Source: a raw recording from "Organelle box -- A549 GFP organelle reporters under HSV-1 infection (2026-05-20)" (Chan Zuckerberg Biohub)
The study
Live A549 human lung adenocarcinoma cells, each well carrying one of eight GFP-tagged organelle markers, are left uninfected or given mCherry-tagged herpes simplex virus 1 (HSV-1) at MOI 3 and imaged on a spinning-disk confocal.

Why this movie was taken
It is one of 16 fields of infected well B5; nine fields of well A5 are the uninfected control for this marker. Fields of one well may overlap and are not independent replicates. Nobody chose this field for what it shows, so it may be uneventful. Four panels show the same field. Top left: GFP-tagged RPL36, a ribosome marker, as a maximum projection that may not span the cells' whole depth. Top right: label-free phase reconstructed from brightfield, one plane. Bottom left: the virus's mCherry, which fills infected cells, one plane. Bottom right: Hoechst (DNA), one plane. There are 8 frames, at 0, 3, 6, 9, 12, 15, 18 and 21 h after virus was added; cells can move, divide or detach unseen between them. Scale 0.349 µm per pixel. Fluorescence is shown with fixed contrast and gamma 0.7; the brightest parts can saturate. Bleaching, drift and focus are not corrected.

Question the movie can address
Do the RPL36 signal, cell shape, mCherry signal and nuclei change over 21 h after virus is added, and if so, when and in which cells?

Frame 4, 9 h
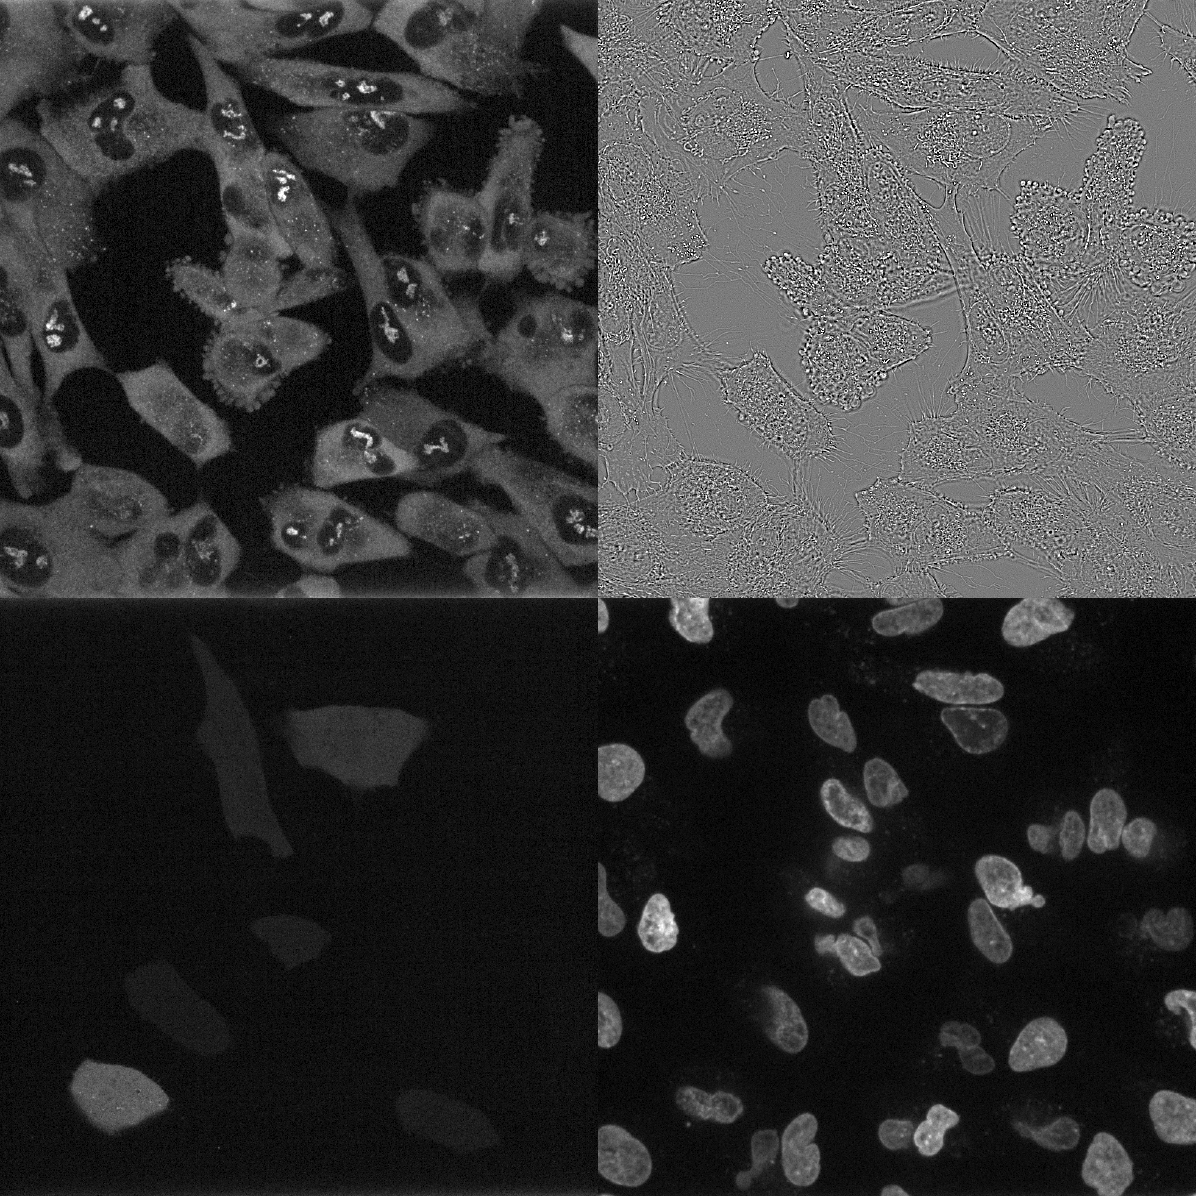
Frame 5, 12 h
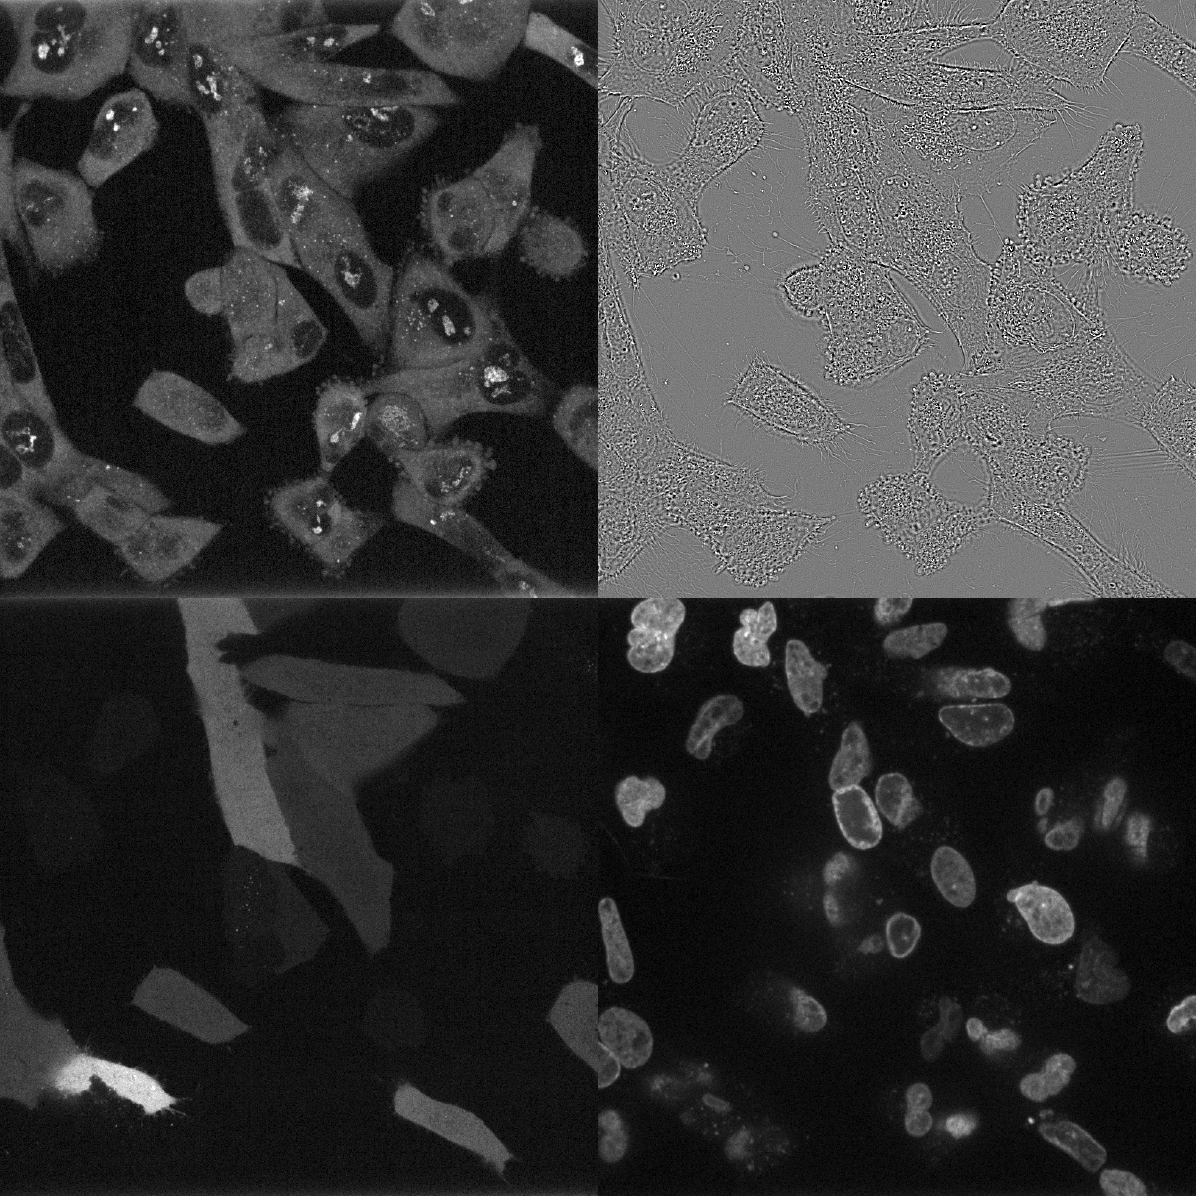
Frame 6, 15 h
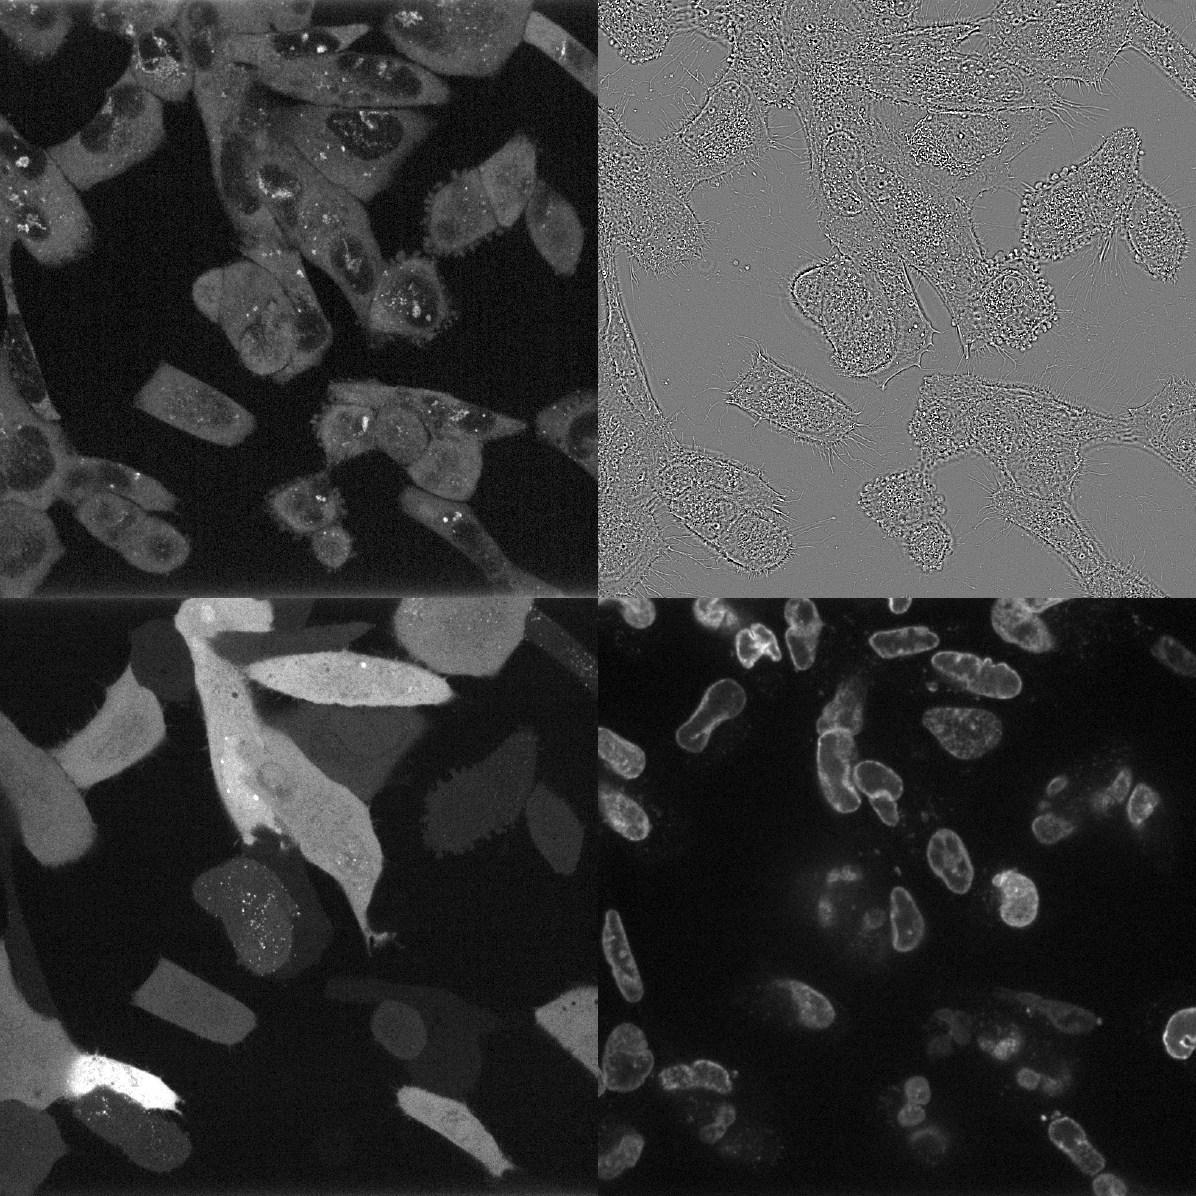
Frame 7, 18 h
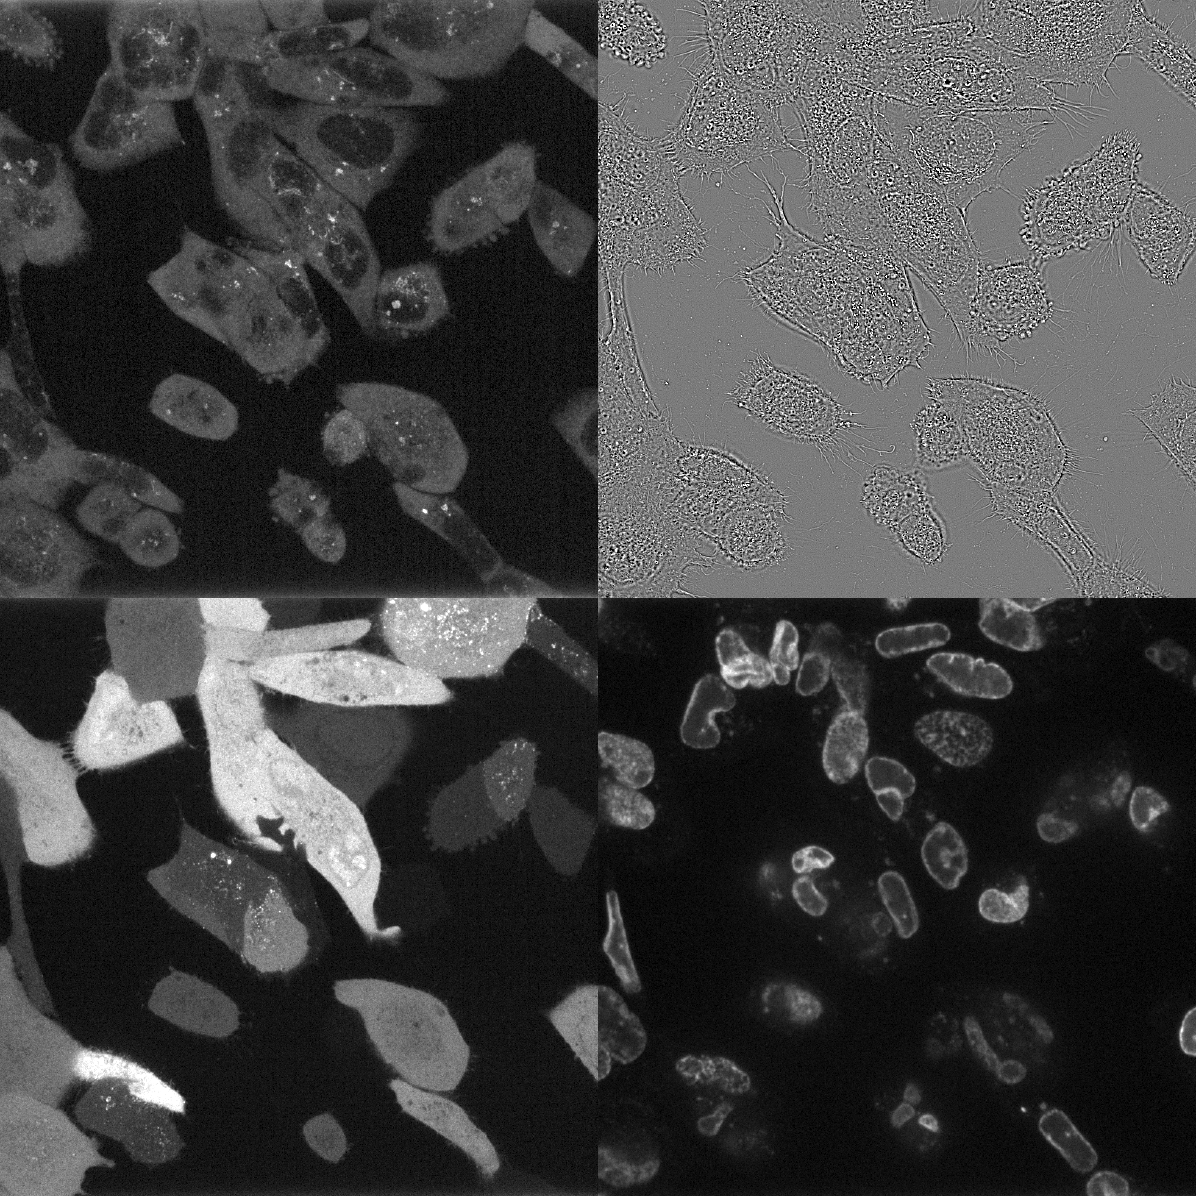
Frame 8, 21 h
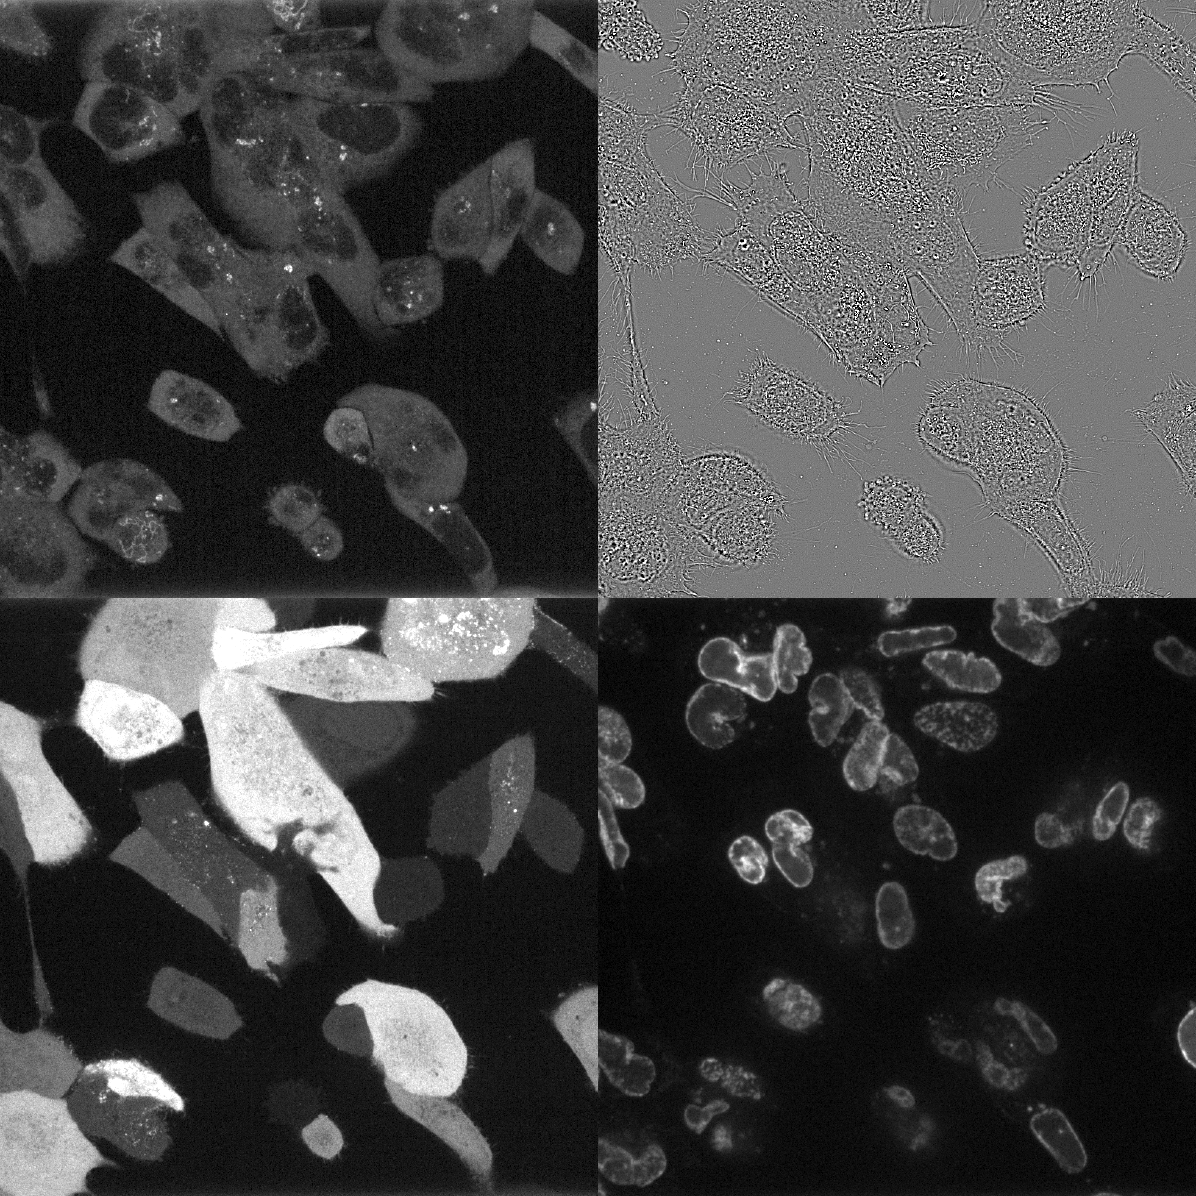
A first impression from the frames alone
Bright extranuclear RPL36 threads and networks appear late, as nucleolar RPL36 disappears. At 18 h, threads and clumps lie between nuclei in the upper left cell. By 21 h a network fills a small lower-left cell that showed only dots at 18 h, with similar tangles at the top edge. Ordinary ribosomes are diffuse, so a filamentous RPL36 pattern is unexpected. Possibilities, all inferred, are orphan ribosomal protein aggregating when assembly fails, tagged protein bound to a virus-remodelled membrane or cytoskeletal structure, ribosome-dense ER sheets, or extruded nucleolar material. The background offers no explanation.

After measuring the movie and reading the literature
Ribosome marker forms threads in herpes-infected cells
In about eight cells spread over four fields of one herpes-infected well, and in none seen in two uninfected fields, a ribosomal protein that is normally diffuse or in nucleoli also appears from about 15 hours as bright threads that mostly seem to lie outside the nucleus, but what the threads are cannot be told from these movies.

The tests that would decide this cannot be run here: a z-stack, an organelle or nucleolar marker, endogenous RPL36 and a second infected well. So I claim a pattern, not a cause.

RPL36 is a large-subunit ribosomal protein. In uninfected A549 cells the tagged protein is smooth in the cytoplasm and bright in nucleoli, with round cytoplasmic puncta in a few large cells. In the infected field all three named structures exist. At 21 h a small lower-left cell holds about 52 µm of branched thread where the same box held 3-8 µm at 12-18 h, 82% of it outside Hoechst. At 18 h the upper-left cell has threads between its nuclei, 95% outside. The top-edge tangle is bright, but half of it overlaps Hoechst.

Onset is by 15 h, not 18 h, and threads do not simply replace nucleoli: one 15 h mesh coexists with a bright nucleolar body, and the lower-left cell lacked bright nucleoli well before its network.

By eye, about 8 cells in four of four infected fields have threads, against none in two uninfected fields. With labels hidden, clear threads were in 5 of 20 late infected windows, 0 of 10 uninfected and 0 of 8 early ones; B_5_4 was only doubtful. Against the uninfected windows alone that is weak, about 0.11, and all infected fields come from one well. Automatic ridge measures failed to isolate threads, and ridge scores were even higher in control and early windows.

Could the processing have made it? The fixed contrast did not saturate the threads, and shrinking the image would blur, not create, branches that neighbouring cytoplasm lacks. The projection is the real concern: it can stack nucleolar threads from a nucleus above or below the Hoechst plane onto the cytoplasm, and can join separate dots at different depths into apparent lines. This is possible in the top-edge cell and the 15 h mesh, and less likely, not excluded, in the lower-left cell and the upper-left cell at 18 h. Folds are unlikely, since mCherry has no matching ridges, though it is one plane. Some lower-left dots at 15-18 h overlap mCherry granules.

A virus-remodelled tubular organelle fits the shape, but threads giving way to clumps fits aggregation as well, and a preprint reporting blocked mitochondrial fusion argues against mitochondria. The nearest paper places ribosomal proteins in nuclear VICE domains (PMC12204162). Threads that appear cytoplasmic are what remains new, after ten limited searches.

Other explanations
(a) Aggregated orphan or misfolded ribosomal protein (about 30%). For: threads and clumps occur together and replace one another, and many infected windows held only clumps or puncta; orphan r-proteins aggregate in yeast; ribosomal proteins enter HSV-1 VICE domains. Against: open branched networks are unusual for aggregates; VICE domains are nuclear. Untested: chaperone, ubiquitin or p62 stain.
(b) Nucleolar material, inside an out-of-plane nucleus or released (about 25%). For: stretched nucleolar threads occur inside nuclei at 12-18 h; GFP is a projection and Hoechst one plane; only 50-61% of thread pixels are outside Hoechst in the top-edge cell and in the upper-left cell at 15 and 21 h. Against: 82-95% outside in the lower-left cell and in the upper-left cell at 18 h; no visible nucleolar source in the lower-left cell at 12-18 h. Untested: fibrillarin/NPM1 and z-stack.
(c) Folds, edges or an overlying cell (about 3%). Against: interior position, and no matching mCherry ridges at 21 h (r 0.06, 0.01, 0.01, within null), though mCherry is one plane.
(d) mCherry bleed-through or autofluorescent granules (about 2% for threads). For: lower-left dots at 15-18 h do correlate with mCherry granules (r 0.33, 0.24; null SD 0.08-0.09). Against: the 21 h network does not (r 0.06).
(e) Behaviour peculiar to the GFP tag: not testable here and compatible with all of the above.

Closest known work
NEAREST, opened in passages: PMC12204162. HSV-1 draws six HaloTag ribosomal proteins, including RPL3 and RPS6, into VICE domains by 8 hpi. Same: virus-driven relocation of tagged ribosomal proteins into bright assemblies. Differs: nuclear foci in fibroblasts; a search within it for RPL36, 'thread', 'cytoplasmic aggregat' and A549 returned no relevant passage. Left as new: thread-shaped, apparently cytoplasmic RPL36-GFP after 15 h, in about 8 cells.
PMC9262197 (passages): elongated, branched mitochondria in HSV-1 (20.5 versus 7.0 branch nodes). Same shape; no ribosomal label.
PMC11045090 (passages): thin elongated perinuclear mitochondria, more ER contacts; no ribosomal label in the passages read.
PMC13585023 (passages): HSV-1 inhibits mitochondrial fusion; speaks against the mitochondrial reading.
PMC6453566 (passages): orphan r-proteins aggregate in yeast.
PMC3019417 (abstract only): nucleolar proteins redistribute in HSV-1.
PMC5623831 (abstract only): cytosolic ribosomes on mitochondria.

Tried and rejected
Measurements that did not support the finding:
- Strict automatic bright-pixel and ridge count (an earlier try, a check, gave nothing). Infected fields at 21 h 139-229 bright px per 10,000, controls 71-94, but infected fields at 0-3 h were already 71-237, and it missed most of the lower-left network. Counts neither way.
- Elongated-object count: contaminated by nucleoli and frame borders; its outside-Hoechst object count stayed 0-5 in all fields.
- Window ridge scores: higher in controls and at 0-3 h than late infected, because of texture in thin cytoplasm and nucleolar edges. Ridge density alone cannot find threads.
- Two control boxes of a check score 112-129 px because they contain nucleoli.
- Of 20 infected late windows 12 showed no threads.
Weak support kept with a caveat: bright area outside Hoechst rose 338 to 1056, 303 to 819 and 997 to 1686 px in three infected fields while cell cover halved, and did not rise in two controls (294 to 245, 321 to 268); it counts clumps and out-of-plane nucleoli too, and B_5_7 was not measured.
Not run: z-stack, co-stains, other RPL36 wells (none available).

